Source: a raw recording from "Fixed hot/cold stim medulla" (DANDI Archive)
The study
Live larval zebrafish are imaged while the water flowing past them is warmed and cooled, to ask how medulla neurons represent hot and cold.

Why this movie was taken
It is one of many; planes were recorded one after another, each during its own run of the same temperature sequence. This is plane index 17 (depth not stated) of fish 89, 7 days old, nac -/-, Elavl3-H2B:GCaMP6s. The indicator sits in neuronal nuclei: each small spot is a nucleus, brighter when its neuron is active. The plane is aimed at the medulla but may include neighbouring regions. One grey panel, 0-1068 s, 171 frames, each a 6.3 s average, so faster events are blurred. Pixels 0.893 µm; fixed contrast, gamma 0.75, smoothed. No motion or bleaching correction; fine speckle is photon noise, focus may drift, and the view may be rotated or mirrored. Approximate water temperature (°C): 24.6 at start; 18.0 by 76 s; 25.6 at 103; 23.7 at 134; 31.3 at 159; 28.4 at 192; 34.5 at 220; near 32.4 from 249-317; cools to 17.5 by 411, held to 497; near 25.2 from 536-624; 33.1 at 662; 32.0 at 740; near 25 from 804-863; near 17.7 from 919-969; 29.8 at 1005; 24.9 at 1049; 31.2 at end.

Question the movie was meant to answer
Do nuclei in this plane change brightness with water temperature, and if so, which and when?

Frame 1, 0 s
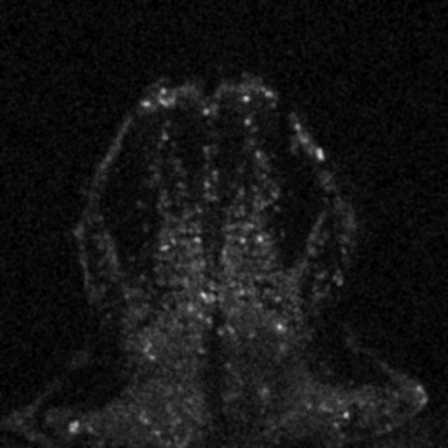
The brain of a 7-day-old zebrafish is at its starting temperature, about 24.6 °C, just before the water cools to 18 °C. Longitudinal columns of neuronal nuclei flank a darker midline, as expected of the hindbrain. The dark zones beside them are probably fibre-rich neuropil, since H2B holds the indicator in nuclei. The broad lobes at one end may belong to a neighbouring region.

In earlier larval zebrafish work, trigeminal sensory neurons carried heat signals from the head into the hindbrain, where some neurons followed temperature and others its rate of change. These circuits help the fish steer and adjust its swimming. When a neuron fires, calcium entering its nucleus brightens GCaMP6s; the nuclear signal rises and fades slowly, so it outlasts the spikes.

Most nuclei are now dim, while a few stand out beside the midline, more laterally and along the tissue edge. These may be active neurons, but one frame cannot separate activity from strong indicator expression. The repeated warming and cooling will test whether particular nuclei prefer heat, cold or change. Because temperature can also alter indicator brightness and focus, a convincing response should involve some nuclei but not their neighbours, and recur with similar temperatures.

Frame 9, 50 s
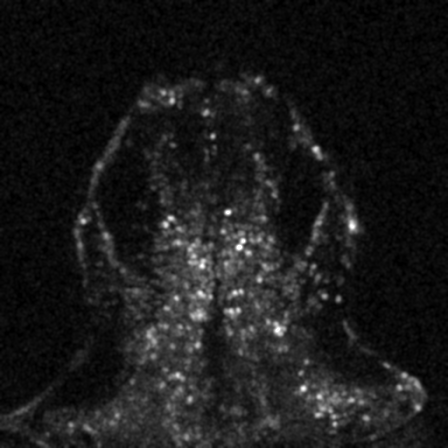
A subset of neurons becomes active as the water heads from 24.6 toward 18 °C, consistent with a response to cooling. Between 31 and 44 s, nuclei on both sides of the midline brighten sharply, and more join by 50 s. So does a group in one broad lobe, with much less change in its partner. The brain tapers away from these lobes toward the spinal cord, so the lobes lie at its front and the narrow columns toward its rear. Many neighbours and these rear columns stay dim, so a general effect of cold on GCaMP6s cannot easily explain the whole pattern, though it may add to it.

The staggered recruitment could reflect different cold thresholds or sensitivity to falling temperature, with calcium building up slowly in nuclei. Arousal or swimming could also recruit these cells; one cooling step cannot decide.

The focal plane shifted during the first 20 s or so, replacing many nuclei, so those that stood out at 0 s cannot be used as a baseline. A small lateral cluster brightened during that shift, making its early rise less certain.

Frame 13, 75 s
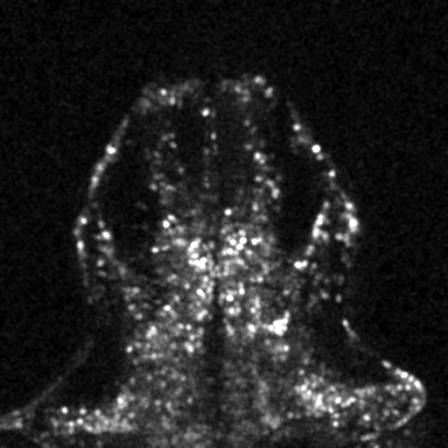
Cooling recruits more hindbrain neurons as the water nears 18 °C. A lateral cluster on one side brightens and enlarges steadily from 50 to 75 s, while a group beside the midline on the other side climbs mainly by 63 s. Its counterpart across the midline gains several nuclei only at 75 s. These staggered, lasting rises fit different cold thresholds, or neurons that integrate cold input; slow nuclear calcium adds to the build-up, and sensitivity to the falling temperature is not excluded.

The second broad lobe lights up from 57 s, so its earlier weak response was probably partly a delay or a focus difference. The rear columns, dim before, also brighten late. Rises this widespread, reaching the tissue edge, suggest arousal, a direct cold effect on GCaMP6s or focal drift, since some nuclei in the lobes and near the midline come and go. Yet a few isolated lateral and rear nuclei hold steady or dim, so a uniform brightening cannot explain everything. Rewarming will show which responses reverse.

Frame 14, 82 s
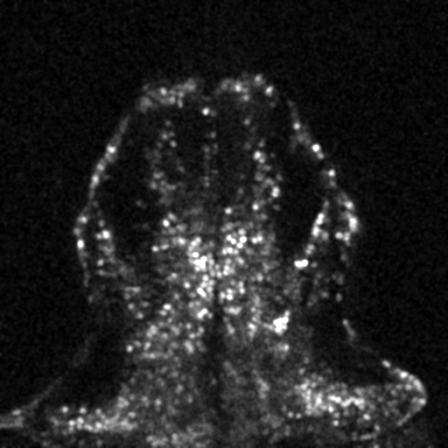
Most neurons recruited by cooling remain active as the water passes its 18 °C minimum and begins to rewarm, to probably about 20 °C by now. The lateral cluster and the groups on both sides of the midline stay bright. These cells may still be driven by cold, since the water is well below its starting temperature. However, nuclear GCaMP6s fades over seconds, so calcium left from earlier firing could look the same, and 6 s of rewarming cannot yet separate cold-level from cooling-rate neurons.

A few cells change. Nuclei just medial to and in front of the lateral cluster dim, while nuclei at the rear edge brighten on both sides and a band within one lobe intensifies. Some of this is probably not activity: in front of the cluster, rounded nuclei become streaks and the lobe pattern rearranges, suggesting that the tissue moved or shifted in focus. The stable clusters are therefore the better cells to follow through rewarming.

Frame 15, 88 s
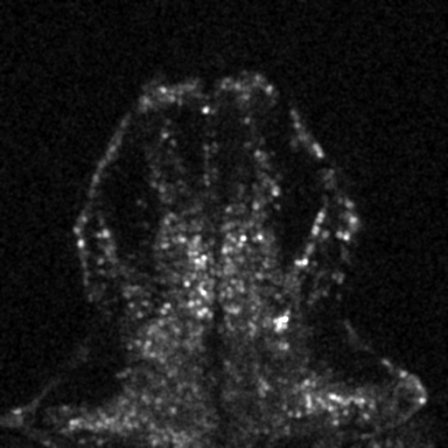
Many cold-recruited neurons probably fall quiet as the water rewarms toward about 21 °C. Nuclei beside the midline dim within one 6 s frame, more completely on the lateral cluster's side; across the midline, several stay bright. The water is still cooler than at the start, so the dimming cells may need stronger cold or a falling temperature to keep firing.

The lateral cluster remains bright, with only slight thinning at its medial side. Its neurons may still be cold-driven, or may hold more residual nuclear calcium; its near-saturated core could also hide a modest decline.

Activity cannot explain all of the dimming. The tissue edge and rear columns fade too, and the rounded nuclei in front of the midline group opposite the cluster blur into haze, pointing to a focus shift or a direct warming effect on GCaMP6s. However, the cluster and an isolated rear midline nucleus persist, so the loss is not uniform.

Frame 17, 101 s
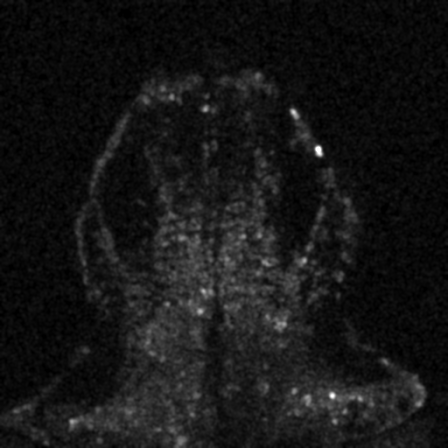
The cold-recruited hindbrain neurons largely fall quiet as the water returns to about 25 °C, near its starting temperature. The lateral cluster dims clearly at 94 s and further by 101 s, so its earlier persistence was a delay, probably residual nuclear calcium or a higher shut-off temperature. Groups beside the midline fade too, leaving a few nuclei opposite the cluster moderately bright. The reversal fits cold-driven cells, but the fall also reaches the lobes, rear columns and the previously steady rear midline nucleus, so reduced arousal or a direct warming effect on GCaMP6s may contribute. Streaking across the hindbrain at 101 s suggests tissue movement as well.

Two spots on the tissue edge, on the cluster's side, brighten instead: one by 94 s, the other at 101 s. They may be cells driven by warming. However, the first was at least as bright late in the cooling and had only dipped at 88 s, so it is not a simple opposite of the cold cells, and a local focus shift could expose both. The coming rise to 31 °C will test them.

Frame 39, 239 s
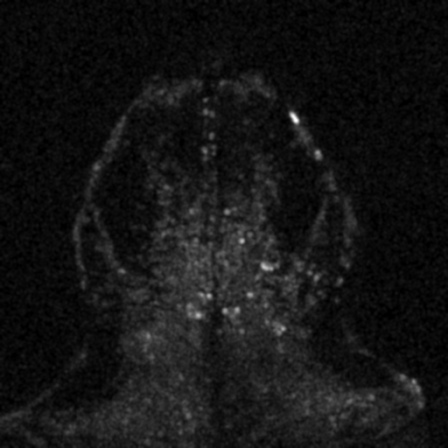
A synchronous burst, not heat, produces the strongest activity of this interval. At 107 s, as the water settles near 25 °C after the cold, nuclei on both sides of the mid-hindbrain fire together as a dense band, along with both rear columns and patches in both lobes. The band is weaker at 113 s and nearly gone by 119 s. Such synchrony fits a swim or arousal bout, perhaps triggered by release from cold, although behaviour is not recorded.

Heating recruits no such population; even near 34 °C most nuclei stay close to their resting level. Small groups beside the midline glow at 170 s, fade by 195 s as the water dips, and return at 214 and 239 s. They were about as bright or brighter at 126 s, near 24 °C, so they do not require heat. A lateral nucleus or tight pair on the edge-spot side brightens abruptly at 239 s, just after the hottest moment, and several rear midline nuclei stand out; a delayed heat response or a small focus shift could do this.

A few lobe nuclei remain active to 126 s and fade by 144 s, perhaps silenced by warming. The edge spots fade by 126 s, and only one is strongly bright at 239 s, which weakens my suggestion that they simply follow warming.

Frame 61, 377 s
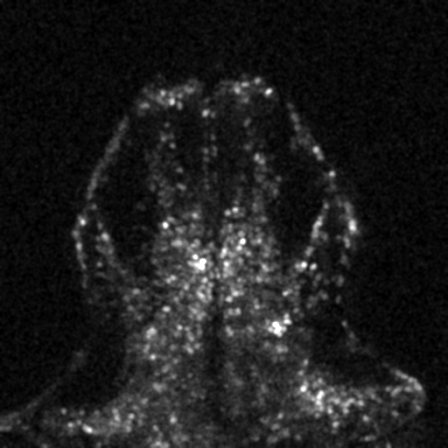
Cooling again recruits a broad hindbrain population, repeating the first cooling response. The lateral cluster leads, brightening by 352 s (roughly 27 °C), with a fainter mirror-image group across the midline. By 377 s (roughly 23 °C) many nuclei on both sides of the midline, both lobes and the rear columns are active. Around 25 °C during rewarming, most of these cells were falling quiet. Falling temperature, or coolness relative to the recent heat, therefore probably drives them more than absolute cold. Arousal, focus or a direct effect on GCaMP6s may still add to so wide a rise.

Some cells behave differently. The lateral pair is bright through the heat but no longer stands out at 377 s, partly because its neighbours brighten. The rear edge spot stays bright to 308 s, then weakens and is nearly gone by 377 s; its partner is bright in sustained heat but was brighter late in the first cooling. This only weakly revives heat sensitivity, since a focal shift could also reveal and remove these cells.

At 283 s, midline nuclei and the lateral cluster brighten briefly in steady heat, so something besides temperature, perhaps swimming, can also recruit them.

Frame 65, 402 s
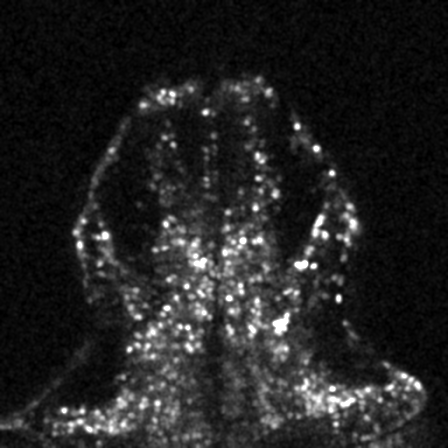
Cooling recruits still more neurons as the water falls from about 23 to 19 °C, and by 402 s most of those already active hold or intensify. The lateral cluster swells into a near-saturated patch by 390 s, so further rises there would be hidden. Nuclei between it and the midline, others across the midline and both lobes strengthen mainly from 390 to 402 s. The rear column on the cluster's side again joins late, as it did in the first cooling. This repeated order favours graded cold thresholds or slow integration, although the temperature is still falling, so a rate response remains possible.

Midline activity does not simply follow the temperature down. Nuclei on both sides, including the compact group opposite the cluster, lose about a fifth to a third of their brightness by 383-390 s and regain it by 402 s, so part of the activity at 377 s was probably a brief bout laid over the cooling response. Nuclei also become crisper from 390 s as haze recedes, so a focus shift probably contributes, including to the isolated lateral nucleus and edge spots that emerge. The coming hold at 17.5 °C should separate cold-level cells, which should stay active, from cooling-rate cells, which should fade.

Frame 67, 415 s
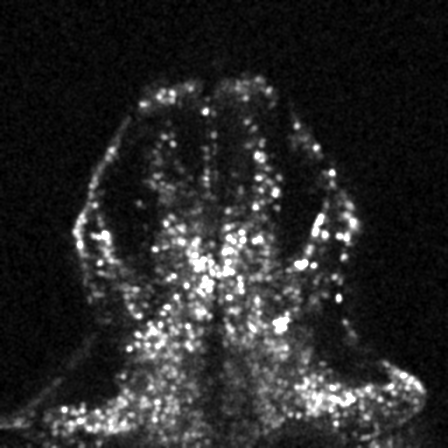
Cooling recruits a concentrated group of neurons around the midline as the water bottoms out near 17.5 °C. Nuclei on both sides, about halfway along the hindbrain, brighten sharply by 408 s. More join or intensify by 415 s, nearly bridging the dark midline. The compact group opposite the lateral cluster, which dipped and recovered by 402 s, is now part of this rise. These cells may need stronger cold or integrate it for longer. A movement or arousal signal is also possible, since midline nuclei flared in steady heat at 283 s.

The lateral cluster stays near-saturated, but nuclei just behind it dim, as do two edge spots on its side, so the increase is selective. Farther forward, streaks give way to rounded nuclei on the cluster's side, and the opposite edge thickens. Movement or focus therefore contributes there, while many midline nuclei keep their places as they brighten. The hold has only just begun, so cold level and cooling rate remain unseparated.

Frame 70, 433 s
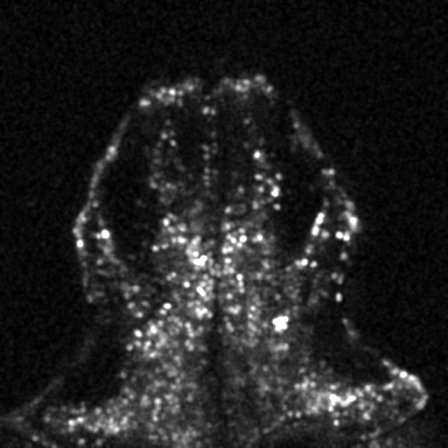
Many cold-recruited neurons quieten although the water stays near 17.5 °C, so they do not simply report cold level. The midline group that flared at 408-415 s fades first: nuclei bridging the midline dim by 421 s, and those on both sides weaken further by 433 s. Both lobes and nuclei medial to the lateral cluster also fade. Many midline nuclei keep their places as they dim, making a focus shift an unlikely full explanation, and a direct cold effect on GCaMP6s should persist in steady cold.

These neurons probably respond to falling temperature or adapt to cold, with slow nuclear calcium stretching the decay; a brief bout of arousal or swimming remains possible. The late midline flare now looks more like a transient than the stronger-cold threshold I suggested.

The lateral cluster stays near-saturated, as expected of sustained cold drive, though clipping could hide a decline. Some midline nuclei also persist. Rear edge spots on its side give way to haze by 421 s, suggesting a local focus change.

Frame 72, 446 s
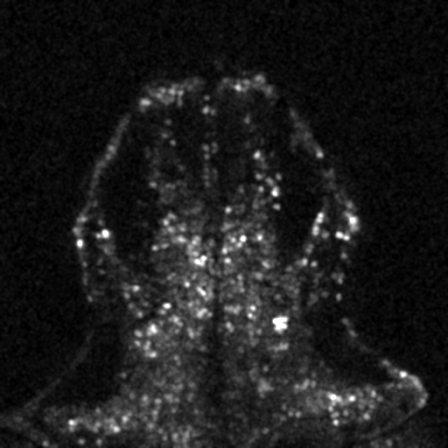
Cold-recruited neurons keep quieting about 35 s into the steady 17.5 °C hold. From 433 to 446 s, nuclei on both sides of the midline, in the group opposite the lateral cluster and in both lobes lose roughly a quarter to a third of their brightness, with little sign of new recruitment. Nuclear calcium and GCaMP6s normally clear over seconds, so a decline this long probably means that firing itself is winding down, as cold input adapts or arousal subsides.

The lateral cluster declines much less, by about a tenth: its core remains saturated while its margin draws in, so the true fall may be larger. The smaller group just in front of it stays moderately bright. Several compact nuclei near the midline and a few rear ones on the cluster's side also persist. These are the best candidates for sustained cold signalling, though some may simply express more indicator.

Parts of the tissue edge dim too, and haze spreads between the hindbrain nuclei, so slight focal drift probably exaggerates the loss. Many fading nuclei nevertheless keep their positions.

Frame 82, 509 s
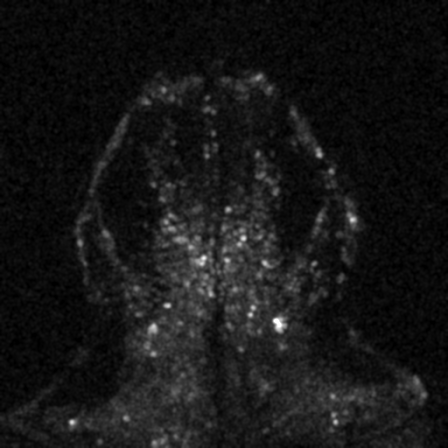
The lateral cluster keeps signalling through the whole 17.5 °C hold, but it adapts. Its core is still saturated at 496 s, some 85 s after cooling ended, yet the cluster as a whole has lost at least a third of its brightness since 415 s. It remains the best candidate for sustained cold signalling, together with a smaller mirror-image group across the midline that holds nearly level from 452 to 496 s. By 509 s, as rewarming begins (probably to about 20 °C), both have started to dim. The two lobes fade to a few isolated nuclei, mostly before rewarming, as expected if cold input adapts or these cells report cooling.

A separate event interrupts the decline: at 477 s, nuclei bridging the midline halfway along the hindbrain flare together, then are dim again by 490 s. The water is steady, so cooling cannot directly explain this flare. It resembles those at 408-415 and 283 s, and strengthens the idea that this group follows swimming or arousal, although behaviour is not shown.

Lateral and edge nuclei also weaken or blur, so focal drift probably exaggerates the wider loss.

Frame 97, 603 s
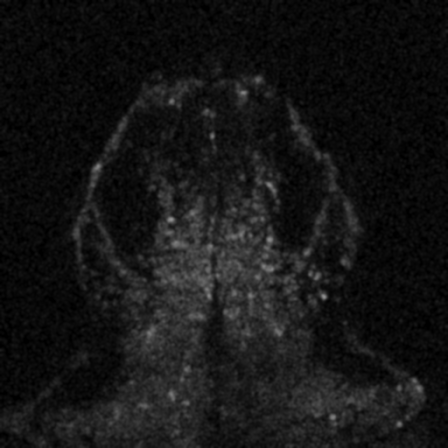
The lateral cluster switches off as the water leaves the cold, which supports the idea that its neurons signal sustained cold. It was still bright at 509 s but is only a faint smudge by 528 s (probably near 23-24 °C), and it stays dim through the 25 °C hold, repeating the first rewarming. A focus shift may exaggerate the loss, since the remnant is streaked.

A different population fires next, in two pulses. Midline nuclei flare at 528 s and subside by 534 s. At 540-546 s a dense band spans both sides of the mid-hindbrain, with the rear columns and both lobes also active; by 553 s it has largely collapsed. Such synchrony fits bouts of swimming or arousal. However, the same band, columns and lobes burst at 107-113 s, also as the water returned to 25 °C, so release from cold may help trigger it.

From 572 to 603 s, most neurons are quiet, with only weak, scattered nuclei changing, as expected if steady neutral water provides little drive.

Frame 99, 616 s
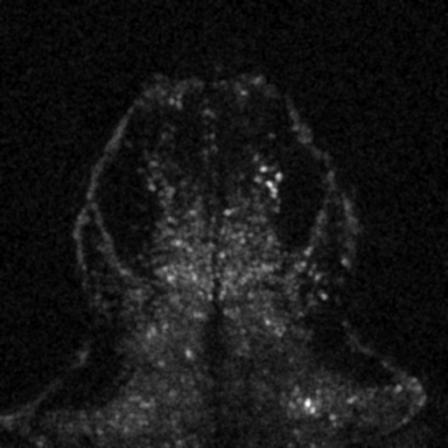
Neurons on both sides of the mid-hindbrain fire in a brief, nearly synchronous burst although the water holds near 25 °C, so a temperature change is unlikely to drive it. Within one 6 s frame, at 609 s, a dense band of nuclei beside the midline turns very bright, along with both rear columns and patches in both lobes. By 616 s the band has collapsed to slightly above its earlier level. Only a cluster in one rear column and two or three nuclei in the lobe on the same side stay bright, through longer firing or slower calcium clearance.

The same combination of regions fired at 107-113 and 540-546 s, each time as the water returned from cold to 25 °C. This burst, over a minute into the hold, shows that release from cold is not required, although it could still promote a bout; swimming or arousal recruiting both sides together fits all three. The fade matches a time constant near 4 s, as reported for nuclear GCaMP6s (PMC8154985), so the firing probably ended within the 609 s frame. Slight movement may still sharpen the burst, since nuclei crispen and the tissue edge breaks into spots.

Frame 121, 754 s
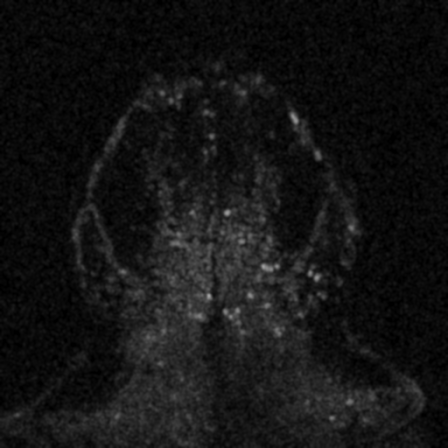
Heating again recruits no broad population and leaves most hindbrain neurons near their resting level, repeating the first hot period. As the water passes about 29 °C, at 641 s, the mid-hindbrain band is dim. The rear-column cluster left over from the 609 s burst fades more slowly, until about 685 s. This probably combines the end of that burst with little drive to cold-recruited cells.

A sparse set stands out instead. A few midline nuclei emerge near 33 °C at 660 s. By 685 s small groups flank the midline, with a short lateral row, a more lateral pair and a rear nucleus beside the midline. Most persist to 754 s, outlasting the burst's calcium, so sustained warmth may drive them. The evidence is weak, however: the midline groups and the pair were as bright or brighter at 126 s, near 24 °C, and only modestly dimmer in the 25 °C hold just past. The pair also dimmed as warming began and returned as nuclei sharpened between 660 and 685 s, so focus may account for much of the change.

The rear edge spot is weak through much of the plateau and bright again by 741-754 s as cooling begins, which weakens the heat explanation I revived at 377 s. The broad cooling response has not begun.

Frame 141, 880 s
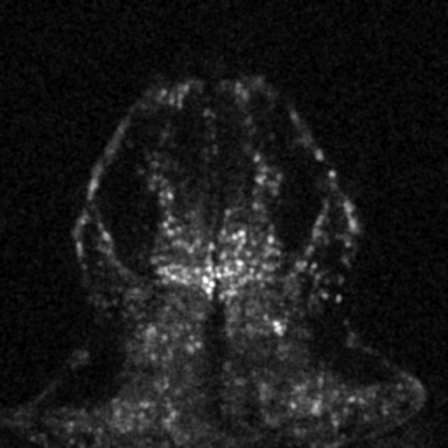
A compact lateral group switches on as the water cools from the heat, and stays on at 25 °C. It brightens by 773 s, is very bright by 798 s and remains so to 861 s, nearly a minute into the hold and too long for residual calcium alone. It sits where the lateral cluster does, and that cluster was quiet at 25 °C after cold. I should therefore correct my account of sustained cold-level signalling: its activity probably depends on recent temperature, perhaps by adapting to prior heat. The focal plane differs between the two holds, so focus may contribute to the contrast.

The sparse midline groups and lateral pair that stood out in the heat weaken by 798 s. Warmth-sensitive cells would do this, but so would the change of plane. The rear edge spots stay bright at 25 °C, so they do not require heat.

Most other neurons change little, apart from a small flicker at 810 s, until 880 s, when the water is again falling, probably to about 23 °C. The mid-hindbrain band, rear columns and lobes then fire together. Cooling may drive this, but the same regions burst at 609 s in steady water, so arousal remains possible. Rearranged edge and lateral spots suggest movement too.

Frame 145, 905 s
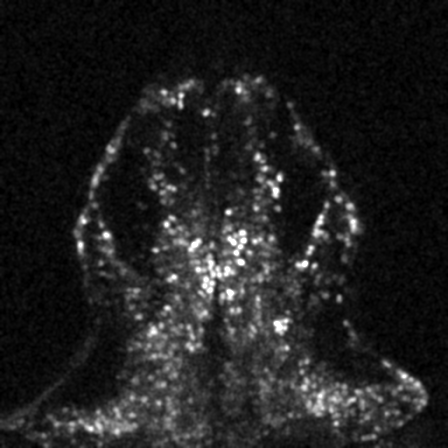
Two kinds of activity separate as the water cools a third time, probably from about 23 to 19-20 °C. The band across the mid-hindbrain is a passing burst: it holds through 886 s and collapses by 892 s, although cooling continues. That favours the swim or arousal explanation for it over cooling alone.

Beneath it, a slower recruitment builds. The lateral cluster intensifies by 892 s and stays very bright, a small group beside the midline on its side climbs from 892 to 905 s, and both lobes gain many active nuclei. These neurons keep rising after the burst ends, as expected of cooling-driven cells, and the pattern repeats the earlier coolings.

At 905 s, nuclei bridging the midline flare abruptly, while the band's lateral arms stay dim. The midline cells can therefore fire without the full burst; their flare resembles the one at 408-415 s, late in cooling, so strong cold may promote it. Nuclei also sharpen, so focus probably exaggerates the rise.

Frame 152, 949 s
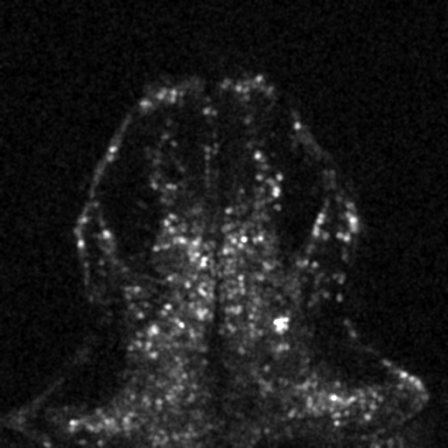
The cold-recruited neurons peak as cooling ends, then wind down while the water stays near 17.7 °C, repeating the second cold hold. Nuclei bridging the midline are brightest at 911-917 s, start to dim by 930 s and are mostly lost by 942-949 s, reopening the dark midline. Both lobes follow a similar course. This fits neurons driven by falling temperature or adapting to cold, with slow nuclear calcium prolonging the fade.

The midline activity that began at 905 s therefore lasted some 25 s or more, unlike the brief flare at 477 s. Because it returned late in cooling, as at 408-415 s, I now think cooling contributes more to this group than my arousal explanation allowed, although swimming could add to it.

The lateral cluster stays near-saturated as its neighbours fade, again the best candidate for sustained cold signalling, with clipping hiding small changes. A few nuclei beside the midline persist more weakly. Edge nuclei dim too, so focus drift may exaggerate the wider decline.

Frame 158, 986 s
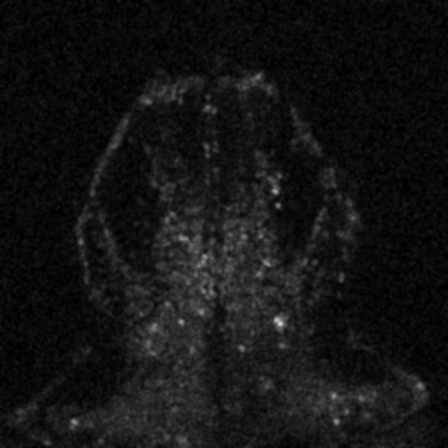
The hindbrain's cold-recruited neurons rapidly fall quiet as rewarming takes over, repeating the first two returns from cold. Activity changes little through 961 s at about 17.7 °C. Nuclei bridging the midline then flare at 974 s, just after rewarming begins, and are fading by 980 s. Release from cold could trigger this flare, but a similar one at 477 s came in steady cold, so swimming or arousal remains as likely.

The lateral cluster stays bright through the hold, supporting sustained cold drive, although it loses about a fifth of its brightness by 967 s. It shrinks further at 980 s and clearly dims by 986 s (probably 22-24 °C), though it remains among the brightest groups. It was very bright at 25 °C after heat, so its firing probably depends on recent temperature or direction of change.

By 986 s the lobes, rear columns and tissue edge dim together and nuclei blur, so focal shift or direct warming of GCaMP6s probably exaggerates the loss. A few rear midline nuclei hold steady, so it is not uniform.

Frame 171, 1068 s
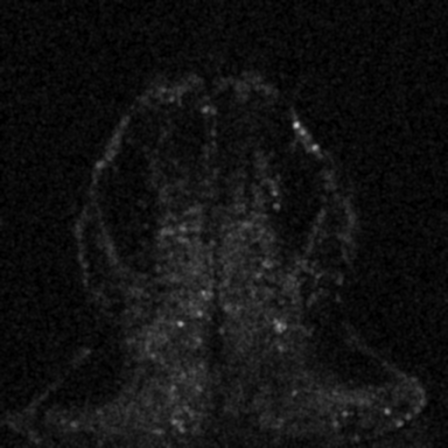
The lateral cluster switches off during rewarming, then fires again under mild cooling, showing that it does not need the water to be cold. It is nearly lost at 999 s and 1011 s, as the water climbs to nearly 30 °C. By 1030 s, on the way down to about 25 °C, it is bright again, with the mirror-image group across the midline that was also active in the long cold hold. These paired neurons probably signal cooling relative to recent warmth, and sustained cold can hold them active. Both are bright to 1043 s; when the final warming begins the mirror-image group fades first, and by 1068 s only the cluster remains, dimmer. The focal plane shifts more here than anywhere else, with rounded nuclei appearing beside the hindbrain at 1030 s, so focus may have helped reveal the pair.

Nuclei flanking the midline, plus one lobe, fire briefly at 999 s and are quiet by 1011 s, when warming has ended; arousal or warming could drive this.

Rear edge spots are bright on both sides near the 1005 s peak, weak by 1043-1055 s, and bright again on the cluster's side at about 31 °C. This partly restores a warmth explanation, although they were also bright at 25 °C after heat.

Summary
Hindbrain neurons, probably driven by temperature input relayed from sensory neurons, fire mainly when the water cools. All three large coolings (31-75, 352-415 and 880-917 s) recruited many nuclei beside the midline, in both lobes at the broad front end and in the columns toward the spinal cord. Firing in most wound down while the water stayed cold (421-509 and 930-961 s), as expected of cells that report cooling or adapt to cold. A lateral cluster adapted but stayed bright through both long holds, then switched off on rewarming (by 528 and 999 s). It also fired at 25 °C after heat (798-861 s), so it probably signals coolness relative to recent temperature.

Heat recruited no comparable population; most nuclei stayed near rest. Brief bursts of a mid-hindbrain band, rear columns and lobes at 107, 540, 609 and 880 s were probably swimming or arousal. Two came as the water returned from cold to 25 °C, one began during cooling, and one came in steady water. Slow nuclear calcium stretched the responses, and focus shifts exaggerated some changes.

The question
Yes for cooling; unproven for heat. The field is sparse at 101 s (about 25 °C), crowded at 433 s (17.5 °C) and sparse again at 754 s (just after the 32 °C plateau). Of about 530 nuclei, roughly three quarters brightened more than 1.5-fold at each cooling peak, against 5% or fewer in either hot plateau. Nuclei were chosen from their brightest frames, which favours responders. The same nuclei responded each time (correlations 0.83-0.86 between coolings), making this the firmest result. The lateral cluster's persistence is clear at 433-496 and 942-974 s, although it lost at least a third of its brightness over the first hold and clipping hides its exact course. The midline groups and lateral pair that stood out in heat (685-754 s) were as bright or brighter near 24 °C at 126 s, and edge spots follow heat inconsistently. Focus drift, possible direct temperature effects on GCaMP6s and unrecorded behaviour prevent firm classification of individual nuclei.

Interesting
1. The lateral cluster is dim at 25 °C after cold (565-603 s) but more than twice as bright at 25 °C after heat (815-860 s). Its neurons may compare present temperature with an adapting reference. The focal plane differed between these holds, but the cluster shone again at 1030-1043 s in a plane more like the first, so I am moderately confident of the difference and less of the mechanism. Approaching one temperature from both sides, with motion-corrected holds of several minutes, would test it.

2. Mid-hindbrain neurons fire together in steady water (609 s; midline subset at 477 s). They may be swim or arousal circuits, which temperature steps can also engage: in three other planes of this fish and one plane of another, many nuclei jumped together near 992-1005 s, during the fast final rewarming, while other bursts came at different times. I am moderately sure. Simultaneous tail recording and faster imaging would test this.

3. The lateral cluster is much stronger than its mirror-image group, although that group is active in both the long cold hold (452-496 s) and the last mild cooling (1030-1043 s). This could mean lopsided temperature coding, but a tilted plane is at least as likely. Volumetric imaging in several fish, with heating or cooling delivered to each side separately, would decide.

